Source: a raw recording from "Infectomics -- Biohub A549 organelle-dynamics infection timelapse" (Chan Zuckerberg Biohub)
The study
Live A549 human lung adenocarcinoma cells with fluorescent reporters are imaged in 3D over time on Mantis, a combined label-free and light-sheet microscope. With this marker, 45 fields were exposed to dengue virus at MOI 5 and 9 were uninfected controls.

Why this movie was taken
It is one of many fields collected to record organelle dynamics during infection, and was not chosen for what it shows. This is a dengue field, MOI 5. Left panel: fluorescence, green = TOMM20 (mitochondria), magenta = pAL40 (viral infection reporter). The record does not explain how pAL40 works; from general knowledge, such flavivirus sensors are anchored in the endoplasmic reticulum and move into the nucleus once cut by the viral protease. Right panel: label-free phase of the same field, one plane. 67 frames, 30 min apart, 4 to 37 h after infection (taking the archive's 'hours post perturbation' as the first frame); 0.227 µm per pixel. Fluorescence is a projection that may not span the cells' whole depth, shown with gamma 0.7 and fixed contrast; the brightest parts can saturate. Bleaching, drift and focus are uncorrected. Virus was added before filming began.

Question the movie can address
Do the reporter's location and brightness, the mitochondria and cell shape change over this period, and if so when and in which cells?

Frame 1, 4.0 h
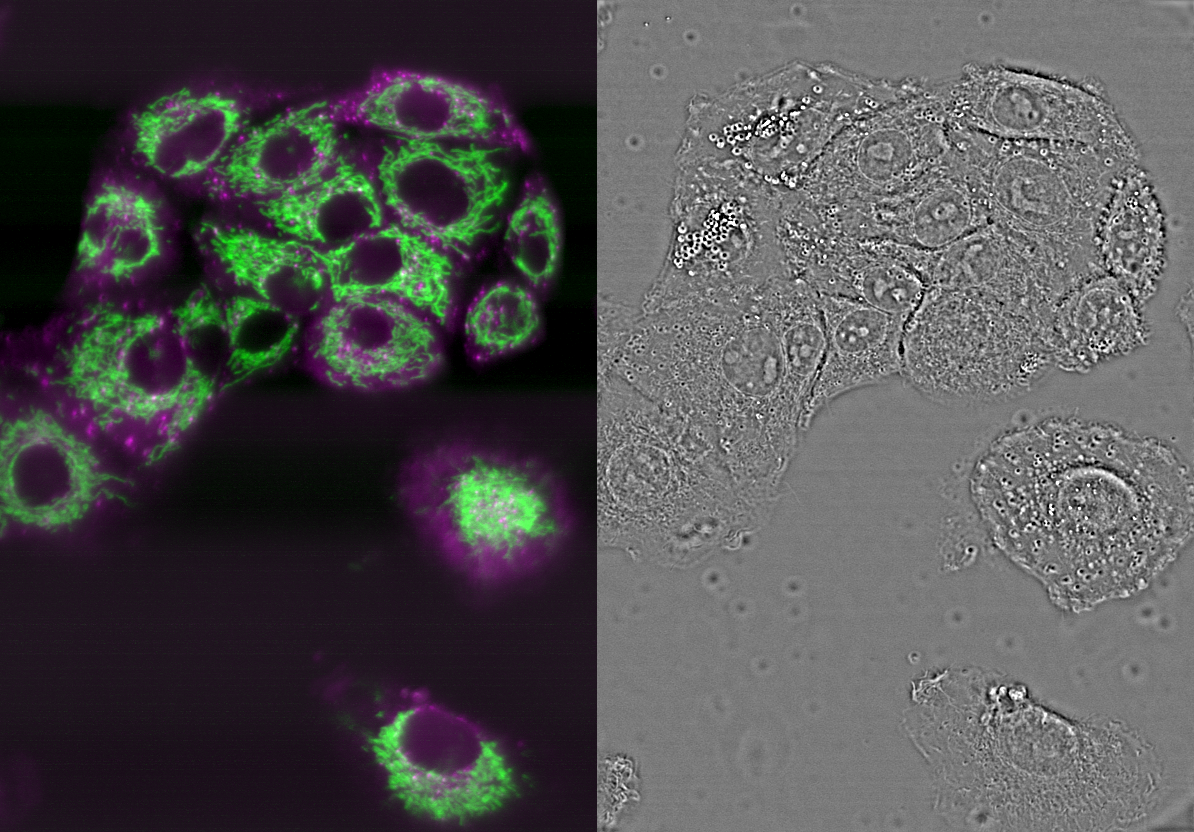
These A549 cells are lung epithelial tumour cells that grow as a cohesive island, here about a dozen tightly abutting cells with two isolated neighbours. TOMM20, part of the import gate in the mitochondrial outer membrane, outlines their mitochondria, which normally fuse, divide and travel along microtubules while supplying ATP and hosting antiviral MAVS signalling. Dengue enters by endocytosis and translates its polyprotein at the endoplasmic reticulum, where its NS2B-NS3 protease cuts both viral and some host proteins. If pAL40 works like similar sensors, that cut would release it into the nucleus, so the movie asks which cells reach this step, when, and whether their mitochondria and shape change.

At 4 h most cells look healthy: long, thread-like mitochondria encircle the nuclei, nucleoli are distinct in phase, and the cells remain spread. pAL40 lies in cytoplasmic puncta and dim peripheral haze, while most nuclei are dark or faint, giving no clear sign of protease activity. The puncta are possibly reporter in vesicles or aggregates. Faint nuclear signal could be light from cytoplasm above or below. Cells already differ: two at the island's edge hold clustered refractile granules, probably lipid droplets or vesicles, and one isolated cell is vesicle-rich with mitochondria massed centrally. Infection cannot be assumed to explain this so early.

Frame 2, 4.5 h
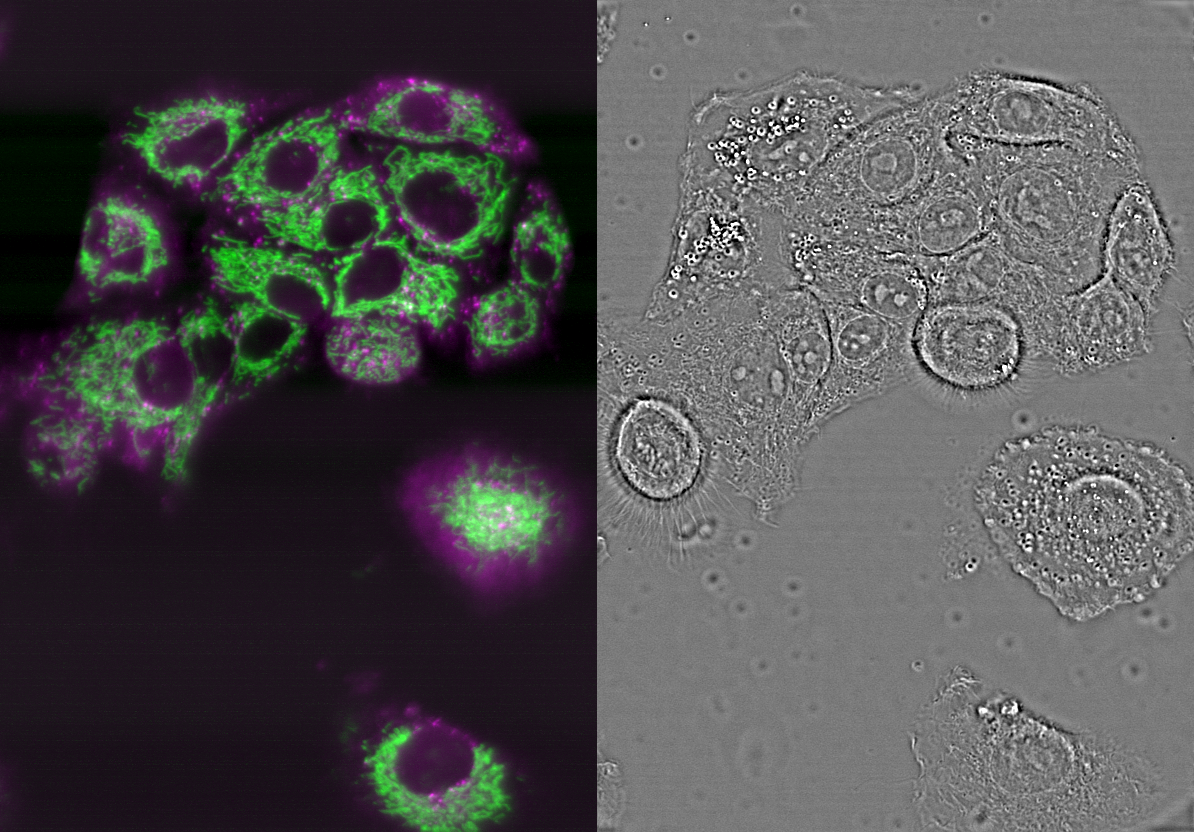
Two cells on the island's lower margin have rounded up within 30 minutes, most likely entering mitosis. Each spread cell has become a compact, phase-bright-rimmed oval, and fine retraction fibres radiate from its edge, still tethering it to its old footprint. In dividing cells generally, Cdk1 loosens focal adhesions while RhoA-driven actomyosin stiffens the cortex, making room for the spindle.

Their mitochondria have also reorganised: the ring around a dark nucleus is gone, and shorter-looking threads mixed with pAL40 puncta now spread across the cell. Drp1-driven fission and nuclear envelope breakdown would fit, though in a taller cell mitochondria could simply overlie the nucleus in projection. Early death or viral injury is less likely, since neither cell blebs and their neighbours stay spread; division soon would settle it.

The other cells keep thread-like networks and dark or faint nuclei, so there is still no sign of reporter release. Any mixing of pAL40 within the rounded cells would not indicate protease cleavage.

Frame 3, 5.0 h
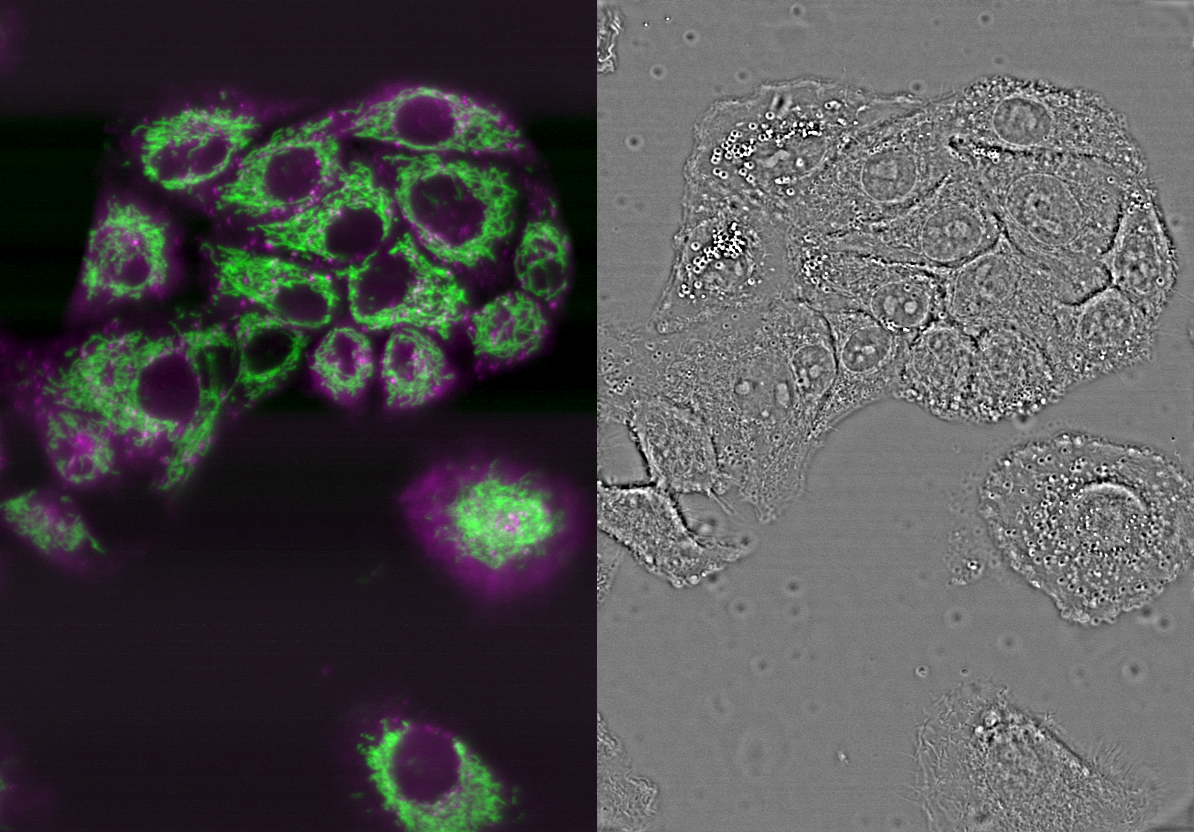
Both rounded cells have divided, confirming mitosis and ruling out early death: each has been replaced by two smaller cells within 30 minutes. The anaphase and furrowing themselves fell between frames; in dividing cells generally, RhoA drives an actomyosin ring that pinches the cell in two. The daughters are already flattening, and one of the left-hand pair extends a pointed process away from the island, probably re-adhering as Cdk1 activity falls and integrin contacts rebuild.

Each daughter inherited a similar-looking share of mitochondria. In the right-hand pair, TOMM20 again forms rings around a small central region, consistent with nuclei re-forming and organelles being drawn back along interphase microtubules. pAL40 is patchy within these centres and concentrated in one left-hand daughter, possibly vesicles regathering near the centrosome. Because these cells are small and still thick, this does not establish nuclear release.

Cells that did not divide keep thread-like mitochondria and mostly dark nuclei, so no infection response is evident yet.

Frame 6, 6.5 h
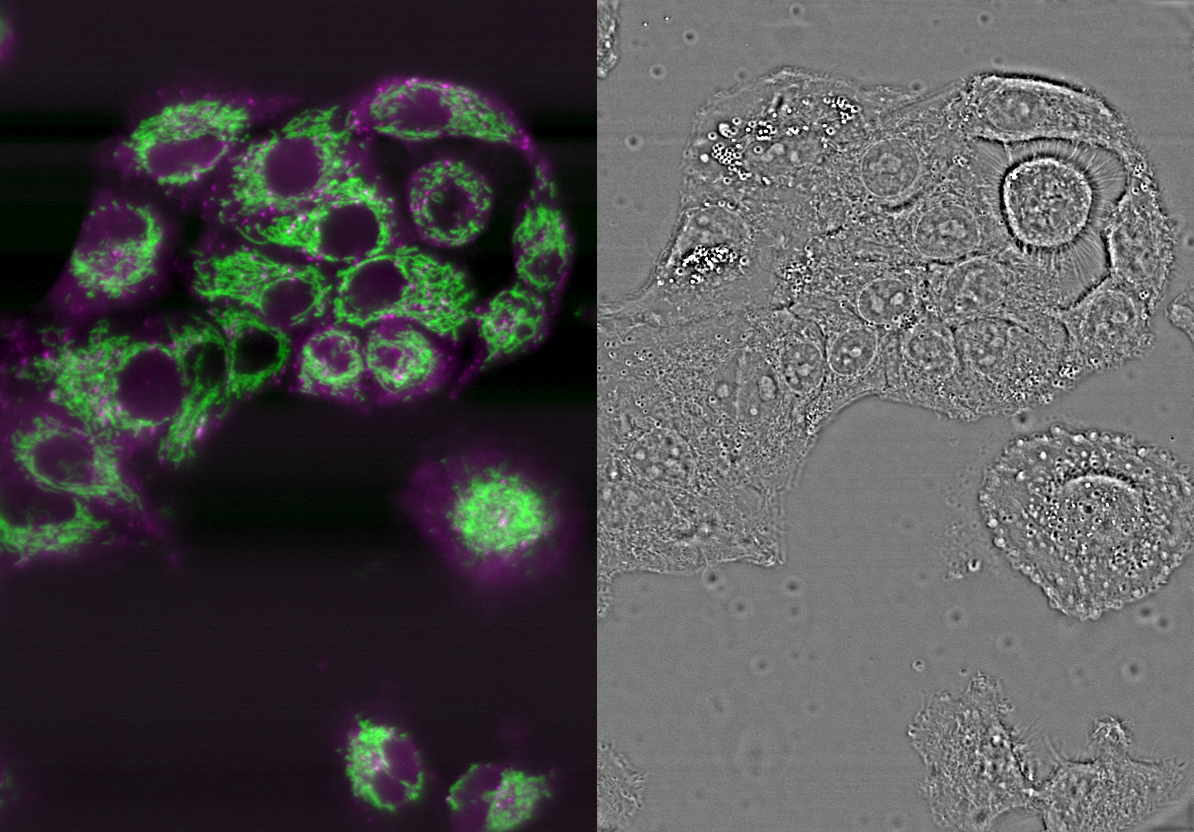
Division continues in this dengue-exposed population. The less granular isolated cell contracted at 5.5 h, was two rounded daughters by 6.0 h, and these were spreading again by 6.5 h. A large cell within the island then rounded up between 6.0 and 6.5 h, its retraction fibres bridging the gap it opened. Its long perinuclear network has become short mitochondrial pieces around a nearly clear centre, which suggests Drp1-driven fission and a spindle excluding organelles. Its neighbours remain attached around it, and there is no blebbing, so prometaphase or metaphase is likelier than death.

The first four daughters have flattened into the island, with distinct nucleoli in the right-hand pair. In the left-hand daughter, the concentrated pAL40 dispersed and mitochondria now surround a darker nucleus, supporting vesicle regathering over nuclear release. Some central haze persists in the right-hand pair, but these cells are still compact. Non-dividing cells keep thread-like mitochondria and show no convincing nuclear gain, so productive infection is not yet detectable.

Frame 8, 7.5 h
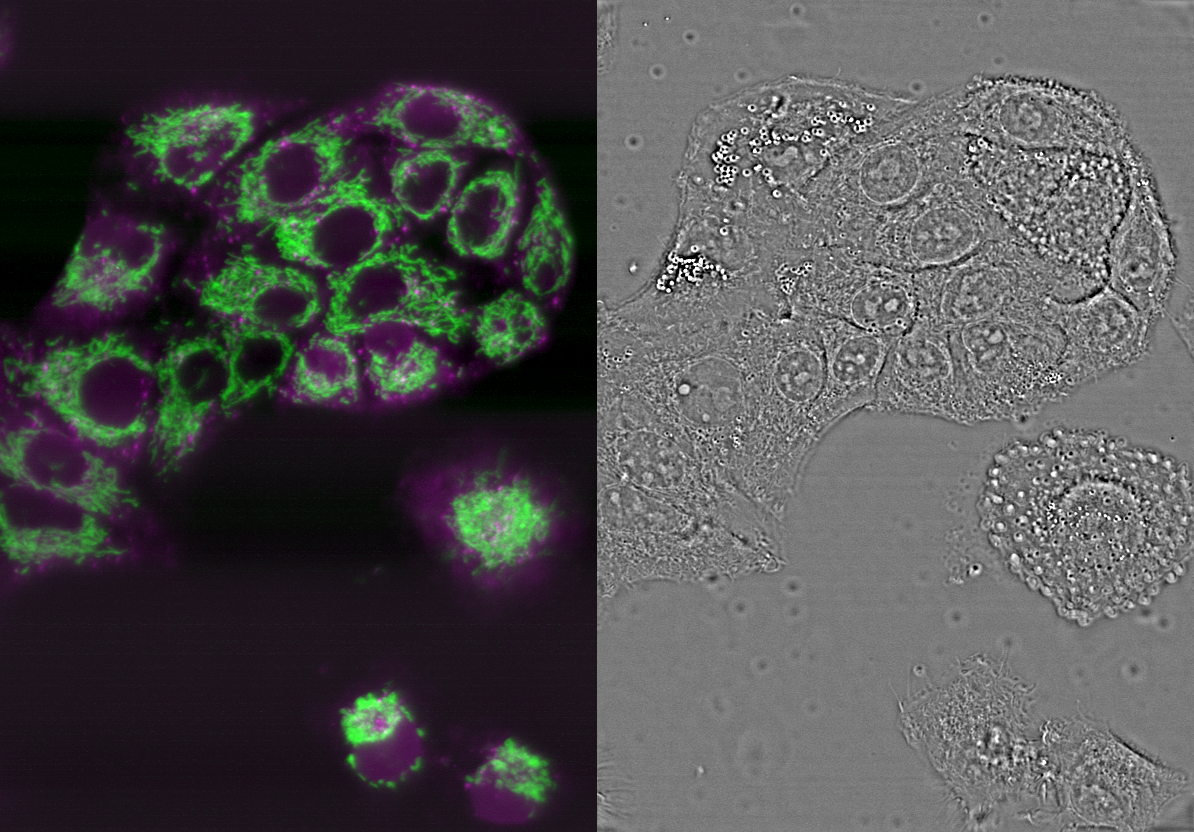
The large cell has completed mitosis, as predicted: it was two rounded daughters at 7.0 h and by 7.5 h both had spread to close most of the gap. Their phase texture is coarsely beaded, probably surplus membrane folded into small blebs and ruffles while adhesions rebuild. TOMM20 has gone from short pieces to longer threads ringing each nucleus, consistent with Drp1 activity falling and mitofusin/OPA1 fusion resuming.

The two isolated daughters have gathered their mitochondria to one side, and pAL40 now fills a rounded neighbouring region, most likely the nucleus. The lower right-hand island pair also keeps central pAL40, with nuclei pushed off-centre. This could be the first protease release: with a similar ER-anchored, NLS-bearing sensor in another cell line, dengue-driven nuclear entry began at about 8 h [PMC9640912]. The signal is still faint, so mitotic mixing or thick overlying cytoplasm could equally explain it. The left-hand pair stays dark, so division alone does not always leave this signal.

The vesicle-rich cell's margin bears more prominent rounded beads, probably blebs or vacuoles. Its mitochondria remain thread-like, so death is not evident.

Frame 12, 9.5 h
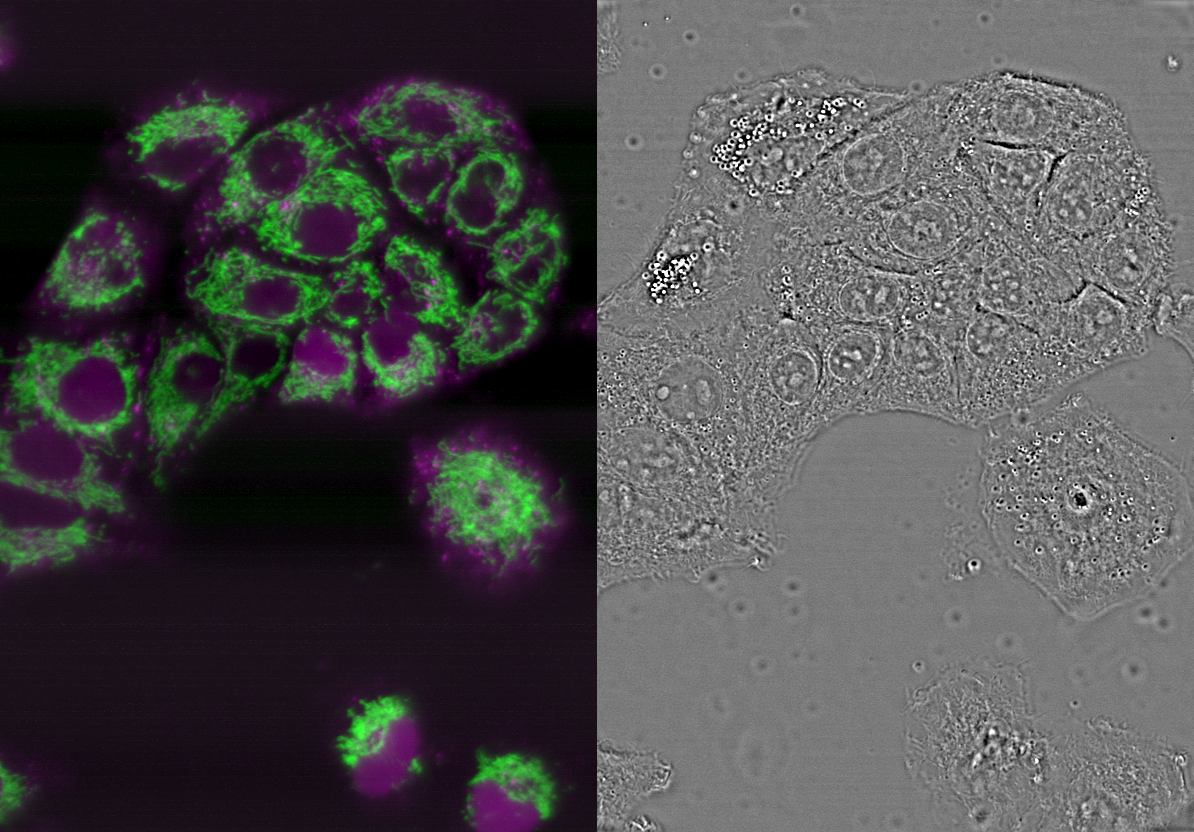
Reporter release into the nucleus is now a stronger possibility in two sister pairs. In the isolated daughters and the lower right-hand island pair, pAL40 fills smooth, mitochondria-free nuclear regions as the cells flatten, so thick overlying cytoplasm is less likely. It has risen in both isolated nuclei and begun to rise in the left island sister, about a fifth above its 8.0 h level, but not in the right one. The timing fits dengue, because a similar sensor began entering nuclei about 8 h after infection in another cell line [PMC9640912]. The right sister's level signal may simply be reporter trapped when its nucleus re-formed, since NLS-driven retention after mitosis could look similar without infection. Other daughters stay dimmer.

An interior cell provides a useful comparison: it rounded up by 8.0 h with a dark, slot-like centre, probably a metaphase plate and spindle excluding mitochondria and reporter. By 8.5 h it was two daughters, whose threads then ringed the re-forming nuclei without comparable pAL40 filling.

The vesicle-rich cell lost its marginal beads by 8.5 h and flattened toward the island, its mitochondria spreading outward. That reversal suggests cortical blebbing and respreading rather than progressive injury, though a dense central body, perhaps a large vacuole, has appeared.

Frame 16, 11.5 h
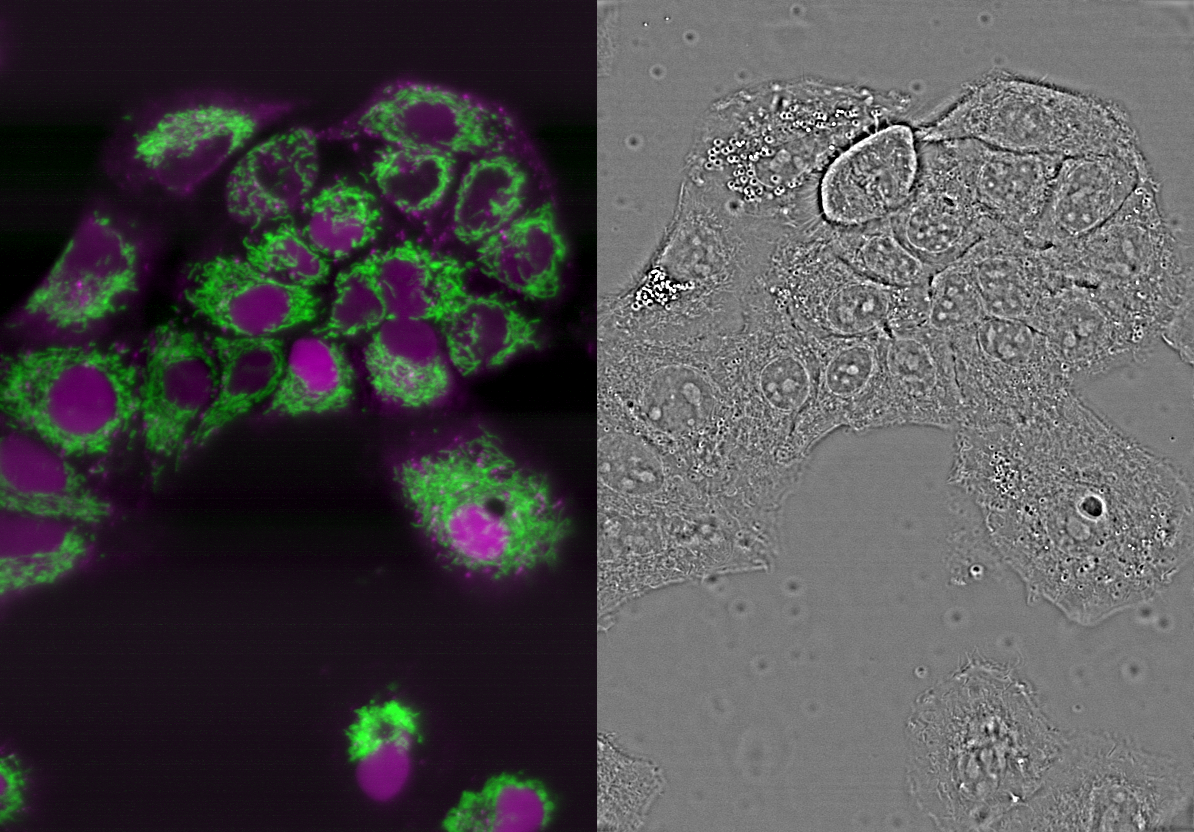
The vesicle-rich cell now gives the strongest evidence for protease-driven reporter release. It did not divide, yet pAL40 emerged in its nucleus at 11.0 h and brightened by 11.5 h while the haze at its periphery fell to less than half of its 9.5 h level. Reporter leaving the cytoplasm as it gathers in the nucleus is what ER release and NLS-driven import should produce, although mitochondria moving aside and the nucleus shifting in depth may have helped unmask it. Its central body excludes TOMM20 and pAL40, fitting a vacuole; the mitochondria remain thread-like.

The lower right-hand island sisters have diverged: pAL40 roughly doubles in one nucleus between 9.5 and 11.5 h but rises only slightly in the other, perhaps reflecting unequal viral translation. Several non-dividing nuclei also brighten modestly. Uninfected cells filmed alongside keep their reporter in the cytoplasm with no such nuclear gain, so simple leakage or rising expression is a weaker explanation.

Another interior cell rounded by 10.0 h and divided by 10.5 h. Its daughters' centres were dim, then filled by 11.0 h, consistent with import of soluble, NLS-bearing reporter into re-formed nuclei. Because the mother's nucleus was already faintly positive, this does not date infection. By 11.5 h its neighbour had rounded, with scattered mitochondrial pieces, probably entering mitosis.

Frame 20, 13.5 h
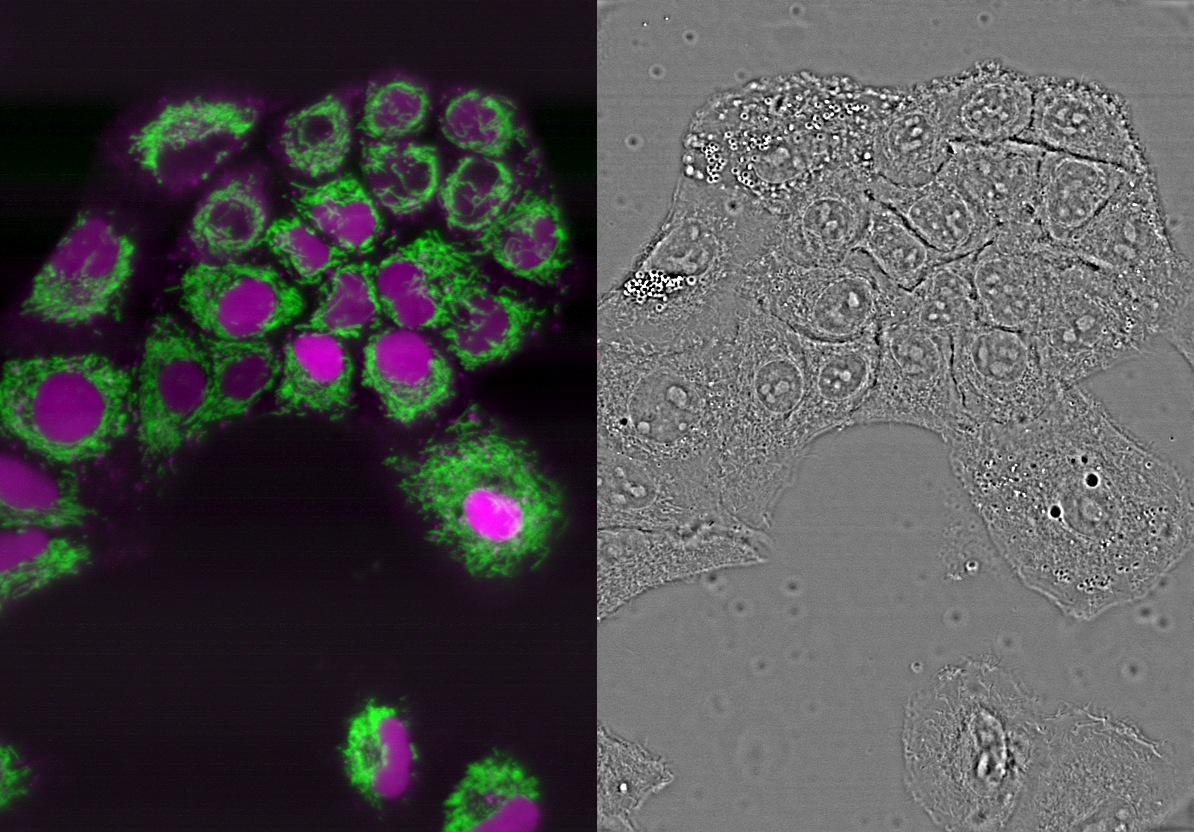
Two processes now run side by side: pAL40 builds up in selected nuclei while other cells keep dividing. The vesicle-rich cell's nucleus brightens to near saturation, and by 13.5 h mitochondria have closed over the space left by its vacuole, now replaced by two small dense bodies. Because brightening continued while that displacement changed, unmasking is a weaker explanation than cleavage and import. The brightest island nucleus climbs further, and its lagging sister rises from 12.0 h, more than doubling by 13.5 h, which suggests delayed protease activity. Many other nuclei rise modestly, and about a dozen are now clearly positive. Nuclei in uninfected fields stay dark over the same hours, so uncleaved reporter accumulating with time does not readily explain the spread.

The rounded cell divided by 12.0 h. Its neighbour on the outer margin rounded at 12.0 h, was a blebbing pair at 12.5 h and had flattened by 13.5 h. The first daughters' nuclei remain dim despite re-forming, so mitosis alone does not fill them.

In one isolated daughter, the nucleus has become an elongated bean beside a mitochondrial ring, perhaps indented by a growing perinuclear compartment. Mitochondria remain thread-like.

